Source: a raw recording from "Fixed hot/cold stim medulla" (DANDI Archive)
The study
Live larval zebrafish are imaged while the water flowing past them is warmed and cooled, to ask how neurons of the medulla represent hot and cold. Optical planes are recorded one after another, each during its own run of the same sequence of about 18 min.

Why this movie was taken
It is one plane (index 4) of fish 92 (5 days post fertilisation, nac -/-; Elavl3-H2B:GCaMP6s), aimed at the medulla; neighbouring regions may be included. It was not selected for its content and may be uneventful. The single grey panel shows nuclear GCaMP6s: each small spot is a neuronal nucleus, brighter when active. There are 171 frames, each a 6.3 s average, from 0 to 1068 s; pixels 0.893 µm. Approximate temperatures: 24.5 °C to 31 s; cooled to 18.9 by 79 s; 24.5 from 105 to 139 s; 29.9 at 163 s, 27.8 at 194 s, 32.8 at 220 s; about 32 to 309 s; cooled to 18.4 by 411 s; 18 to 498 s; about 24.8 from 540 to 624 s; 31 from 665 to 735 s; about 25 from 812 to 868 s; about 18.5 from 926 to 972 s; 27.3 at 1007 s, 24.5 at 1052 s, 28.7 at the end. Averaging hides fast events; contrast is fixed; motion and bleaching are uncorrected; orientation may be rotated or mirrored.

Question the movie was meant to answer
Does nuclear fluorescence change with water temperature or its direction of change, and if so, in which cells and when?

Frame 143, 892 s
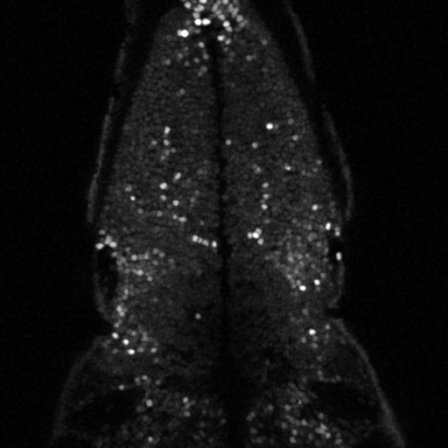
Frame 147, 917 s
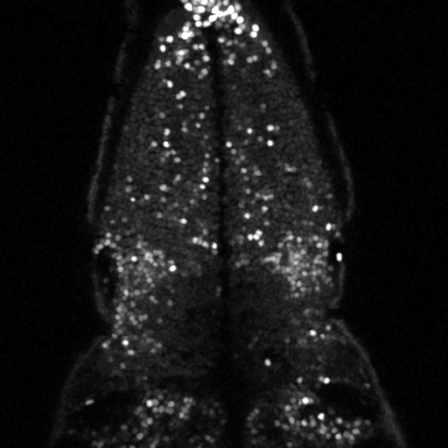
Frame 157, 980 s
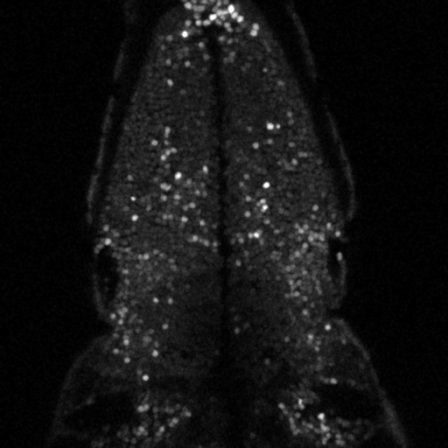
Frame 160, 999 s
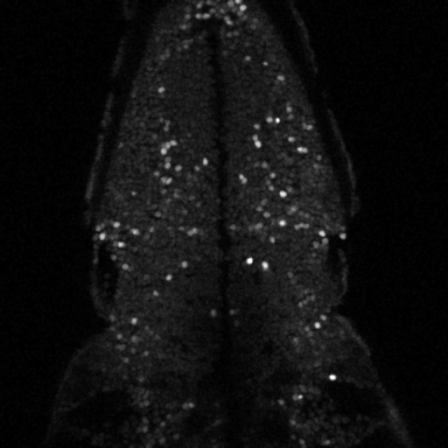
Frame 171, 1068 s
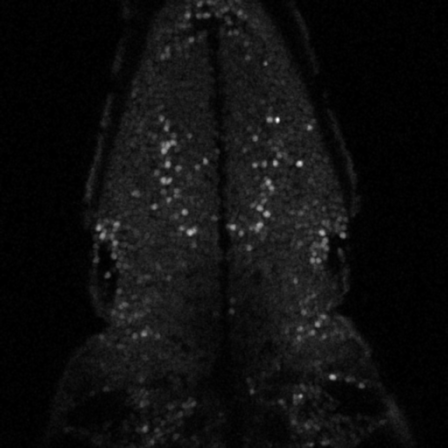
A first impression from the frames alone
Cold-driven lateral groups collapse within one or two frames of rewarming, while the water is still colder than their onset temperature. Frames: both groups are dense at 974 s and about half as bright at 980 s, near 19 °C, although they began rising near 24-22 °C during cooling. From 974 to 980 s the midline row, the four-cell cluster, the bright landmark pair and a compact column trio stay in place, and most stay lit, so plane loss is a weaker explanation here than at 986 s. The same happens by 515 s. Inference: output combines cold level with direction of change, by warming-driven inhibition, by afferents that fall silent on warming, or both. This hysteresis is the best direction-dependent signal in the movie.

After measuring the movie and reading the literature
Adapted cold neurons fall quiet early on rewarming
Groups of cold-responsive neurons in the hindbrain of young zebrafish go quiet soon after cold water starts to warm, most strongly after the water has been held cold, which fits cells that have got used to the cold better than cells switched off by warming itself, although a switch-off is not excluded.

Two lateral groups of neurons in the larval hindbrain light up when the water is cooled. The first reader saw them collapse on rewarming while the water was still colder than their onset temperature. That is correct. At 980 s the cold signal drops to 48% within one frame; 46 of 71 cold nuclei lose more than 30%, median 49%, against 1-41% in the five frames before. At 22 °C the signal was 1.16 on cooling and 0.25 on rewarming. The water averaged about 20 °C in that frame. The tissue shifts as it warms and the plane is soon lost, but at 980 s the fine structure still matches, and shifting or blurring a frame by the observed pixel leaves 99-100% of the signal. Averaging over 6.3 s smears timing but cannot create the drop; the lack of a z-stack leaves a small doubt.

The explanation is less certain than the event. The test that went against my reading comes first. Without a cold hold (episode 1) the raw loop is almost absent: only 31 of 76 nuclei are dimmer on rewarming, against 73 of 76 after the long hold. But nuclear calcium decays slowly, and correcting for an 8 s decay reveals a loop in episode 1 in the main movie (warm/cool 0.32) and in four of the other five. Plane 7 shows it even raw, and plane 1 shows no collapse in episode 3. So that contrast alone does not exclude inhibition by warming. Held-out prediction of the last rewarming was not decisive either.

Adaptation is still the better account. In 335 of 395 cold nuclei over six movies (four planes of this fish, two other fish), more than a quarter of the signal is gone during the hold, before any warming. A model that compares the water with a slowly updated reference beats cold level plus warming inhibition in 6 of 6 movies, and in 24 of 24 fits when the decay is fixed between 3 and 12 s; adding warming inhibition lowers BIC in 2 of 24. After a hold little drive is left, and slight warming removes it. I put this at about 75%, with an important part for warming inhibition at about 18%.

An adapting reference makes cells sensitive to direction, so 'level plus direction' is fair as description; the mechanism is untested. Mammalian cold endings do the same, and TRPM8 desensitisation reproduces their hysteresis (PMC4591370). What is left as new is the place and the time scale. No source paper was found (ten searches). Next: equal ramps after holds of 0, 20, 45 and 90 s, with axial registration and trigeminal imaging.

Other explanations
1. Warming-driven inhibition as an important contributor, about 18%. For: after 8 s decay correction a loop remains without a hold (main 0.32, plane 7 0.09); plane 7 shows it raw (0.60; 61 of 83 nuclei); fish 72 and plane 7 gain from a warming term at 12 s. Against: not needed in 21 of 24 fits. 
2. Afferents that fall silent on warming: compatible with adaptation and perhaps its source; not imaged. 
3. Axial displacement: unlikely for frame 157 in the main movie (texture, blur and control tests), and the groups dim in four planes of this fish; it adds to the loss from frame 158. No z-stack, so not fully excluded; it was not tested frame by frame in the other movies. 
4. General dimming by warmth: 7 non-cold nuclei in the boxes fall to a median 0.86; too small, but few cells. 
5. Temperature lag or coarse interpolation: shifts loop widths; displacement as a thermometer shrinks the episode 3 loop in the main movie. Exact width uncertain. 
6. Bleaching: too slow for a one-frame loss (inference).

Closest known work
Nearest, opened: PMC4591370. Mammalian cold-sensitive nerve endings fire on cooling, adapt at steady cold, fall silent on rewarming and resume later; a model with TRPM8 desensitisation reproduces this and its hysteresis. Same: early silence on rewarming from adaptation. Differs: mouse corneal endings and a model. What is left as new: only the place, bilateral lateral hindbrain groups in larval zebrafish, and an apparent reference time of about a minute. 
PMC12151342 (opened at keyword passages): zebrafish thermal plaid behaviour and modelling in an Elavl3-H2B:GCaMP6s line; no medullary cold-cell hysteresis in the passages returned. 
PMC9831669 (opened at keyword passages): mouse dorsal horn neurons and cold sensitivity; no rewarming curve in the passages. 
PMC4558426 (not opened, abstract): two cold-sensitive ant neurons code different thermal parameters. 
From memory only, a lead: mouse spinal imaging (Ran and colleagues, 2016) on adapting cold neurons; not found in the searches.

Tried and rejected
Plane loss, motion blur or misregistration at 980 s; whole-field dimming. Static cold threshold with decay (R2 0.48-0.73), threshold plus warming inhibition (0.54-0.80), threshold plus rate (0.75-0.90). Divisive adaptation, training R2 0.68-0.81. The subtraction check offered earlier for episode 3 is dropped: the same sum for episode 2 predicts below zero where 0.6 was seen (20 °C). The raw 'no hold, no hysteresis' contrast is weakened by a check. Displacement as a thermometer is only suggestive because offsets drift. A check failed on a missing module.

